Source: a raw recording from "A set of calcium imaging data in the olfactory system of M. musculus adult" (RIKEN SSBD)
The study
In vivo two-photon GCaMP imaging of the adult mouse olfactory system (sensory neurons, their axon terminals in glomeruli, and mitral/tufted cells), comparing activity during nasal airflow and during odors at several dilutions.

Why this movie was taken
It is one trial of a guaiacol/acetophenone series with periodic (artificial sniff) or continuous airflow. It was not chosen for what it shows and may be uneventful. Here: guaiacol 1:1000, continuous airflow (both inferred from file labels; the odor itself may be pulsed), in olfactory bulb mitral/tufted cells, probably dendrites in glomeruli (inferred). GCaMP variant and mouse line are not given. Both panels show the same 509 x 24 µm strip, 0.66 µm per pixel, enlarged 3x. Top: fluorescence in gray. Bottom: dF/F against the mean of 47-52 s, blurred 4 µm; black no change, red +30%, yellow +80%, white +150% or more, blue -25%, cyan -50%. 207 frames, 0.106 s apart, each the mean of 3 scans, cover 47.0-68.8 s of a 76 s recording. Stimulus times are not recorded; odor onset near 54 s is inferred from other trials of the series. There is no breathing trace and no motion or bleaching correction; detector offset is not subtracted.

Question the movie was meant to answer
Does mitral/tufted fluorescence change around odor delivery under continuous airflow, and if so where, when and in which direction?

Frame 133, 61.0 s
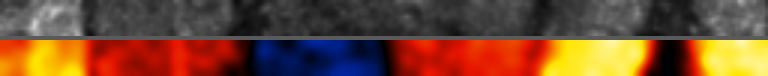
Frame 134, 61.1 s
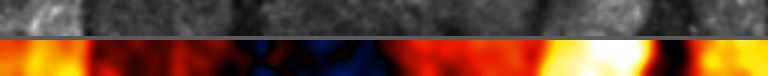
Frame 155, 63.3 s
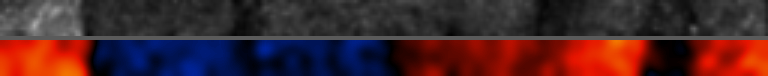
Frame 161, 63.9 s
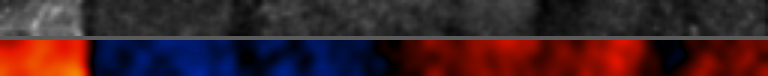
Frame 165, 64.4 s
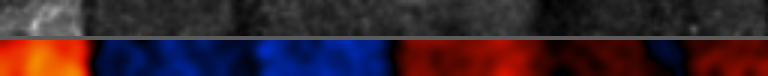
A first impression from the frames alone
After the beat stops, a last pulse appears in the partner and then in the end domain. When the next pulse was due near 61.0 s the third glomerulus collapses instead. The partner rebounds from about 65% to 145% at 61.2 s, and the end domain from about 57% to 190% at 61.5 s. During the beat the end domain lagged only slightly, so a lag near 0.3 s is new. It may be a rebound moving from one glomerulus to its neighbour, independent rebounds, or a small late odor puff reaching only sensitive receptors (all inference).

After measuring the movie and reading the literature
Two neighbouring glomeruli flare separately after odor ends
In one guaiacol trial, after a train of odor-evoked pulses stopped, two neighbouring patches of mouse olfactory-bulb output dendrites each made one more flare, the second about 0.37 s after the first instead of the usual 0.09 s, while another strongly responding patch simply went dark; the cause is untested.

The deciding tests, repeated guaiacol trials aligned on odor offset and imaging of sensory terminals, cannot be run here. What follows is one late pair in one trial.

During guaiacol, the third glomerulus (B), the partner (E) and the end domain (F) pulse every 0.595 s. F follows E by 0.087 +/- 0.014 s at half-rise in 9 of 9 beats (range 0.07-0.105). In the two continuous-airflow acetophenone trials a comparable rhythm appears only with odor, so the beat is probably pulsed odor (inference).

The last beat comes at 60.3-60.5 s. B decays smoothly to baseline and below. E falls below its beat troughs, to 251%, and flares to 570% at 61.18 s. F keeps falling until 61.18 s, to 152%, and flares to 516% at 61.50 s. The gains are about 30 or more times the baseline SD. The half-rise lag is now 0.375 s, and the peaks are 0.22 and 0.44 s later than a next beat. The raw data are averaged over three scans; averaging again in pairs leaves the lag at 0.35-0.36 s, so averaging did not create it. Motion, clipping, repeated frames and the 47-68.8 s excerpt do not account for it either.

The cause is open. Movement from E to F is weakest: E rises within 0.05 s across its width, F within 0.06 s, and the gap is quiet, though release of F by E is not excluded. Separate offset rebounds fit the unequal delays best. A small residual puff runs close behind: E and F have slow tails, and B, silent after guaiacol, makes an extra bump after acetophenone in 2 of 2 continuous trials, 0.06-0.08 s before the predicted next beat. That is what a weak eleventh pulse would give, and it counts against my first reading of that bump as a rebound. Against a simple puff, F should not come last, and F has no late rise in 4 of 4 acetophenone trials. Neither flare in E nor F starts from silence, which weakens classical rebound. Later F bumps hint at a slower rhythm but match no other domain.

The record does not mention the event; the source paper was not found. The nearest paper opened, PMC13066794, reports offset responses and rebound in mouse mitral/tufted glomeruli, with ON and OFF groups nearly separate. Left as new is only this: two strongly ON neighbours that keep a tight lag during pulsed odor and lose it in one last flare. It is a lead, of modest interest.

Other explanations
1. Small late or residual odor puff reaching only sensitive glomeruli (about 33%). For: slow tails in E and F to about 64 s; B, slower at guaiacol onset (half-rise 55.02 s against 54.84-54.86 s), stays silent; B makes an on-schedule eleventh bump after acetophenone in 2 of 2 continuous trials. Against: a puff like the beats should keep the 0.07-0.105 s lag, and F, which starts no later than E at onset, flares last; F has no late rise in 4 of 4 acetophenone trials. A slow, rounded puff with different thresholds could stretch the lag.

2. Intrinsic slower rhythm released when forcing stops, such as tufted-cell bursting or breathing (about 15%). For: F bumps at 61.5, 62.45, 63.4 and 64.25 s. Against: the last two are small, F's tail does not correlate with C, D, E or gap (r -0.06 to 0.12), and F's baseline shows no such rhythm.

3. Activity passing from E to F, or F held down by E and released (about 8%). For: the order and similar post-event traces (r 0.91 at 0.31 s). Against: n = 1, no gradient, quiet gap. Not excluded without perturbation.

4. Motion, focus, clipping, averaging or display artefact (about 2%): checks exclude the obvious forms.

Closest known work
Nearest: PMC13066794 (opened at search words). Mouse mitral/tufted dendrite imaging by glomerulus at 15-19 Hz, with OFF responses after odor end, including rebound excitation after suppression. Same: post-odor events in M/T glomeruli. Differs: its ON and OFF ensembles are nearly mutually exclusive, whereas E and F are strongly ON and also flare late. Left as new: the loss of a tight E-F lag when a pulsed drive stops, seen once.
PMC3578271 (opened): juxtaglomerular cells with OFF responses and rebound above baseline after inhibition (4 of 7). Differs: single cells, odor pulses of about 2 s.
PMC8127944 (opened): M/T glomeruli under odor plumes; its window includes 1 s after the plume because inhibition can cause rebound in tufted cells (citing Cavarretta 2018). Offset pulses not analysed in the passages read.
PMC6397952 (opened): some M/T cells respond to concentration decrements. Differs: sniffed steps, spikes.
PMC8059884 (opened): glutamate drive onto M/T dendrites sometimes decays slowly after odor end; its reference list includes Balu and Strowbridge 2007 on mitral rebound discharges (not opened).
PMC3027679 (opened): in rat, continuous nasal airflow alone gives no slow rhythm.
PMC11908152, PMC6597857, PMC4219419 (opened): no relevant match.

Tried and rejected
Propagating wave: half-rise shows two flat steps and no gradient. Ordinary next beat in E and F: late by 0.22 and 0.44 s. Flicker or motion: gap and B carry no step. Frame averaging: pair-averaging leaves the lag at 0.35-0.36 s. Shared slow rhythm in the tail: no correlation. Repeat: no E/F pair in 4 of 4 acetophenone trials. A second guaiacol file was refused. Withdrawn from my first draft: late bumps of B and D after acetophenone as support for delayed rebound. B's bump is on the beat schedule, and D's may be its delayed response to the last pulse. The 'late gain' of a check for D in movies 73/74 started on the rising limb and was not used.

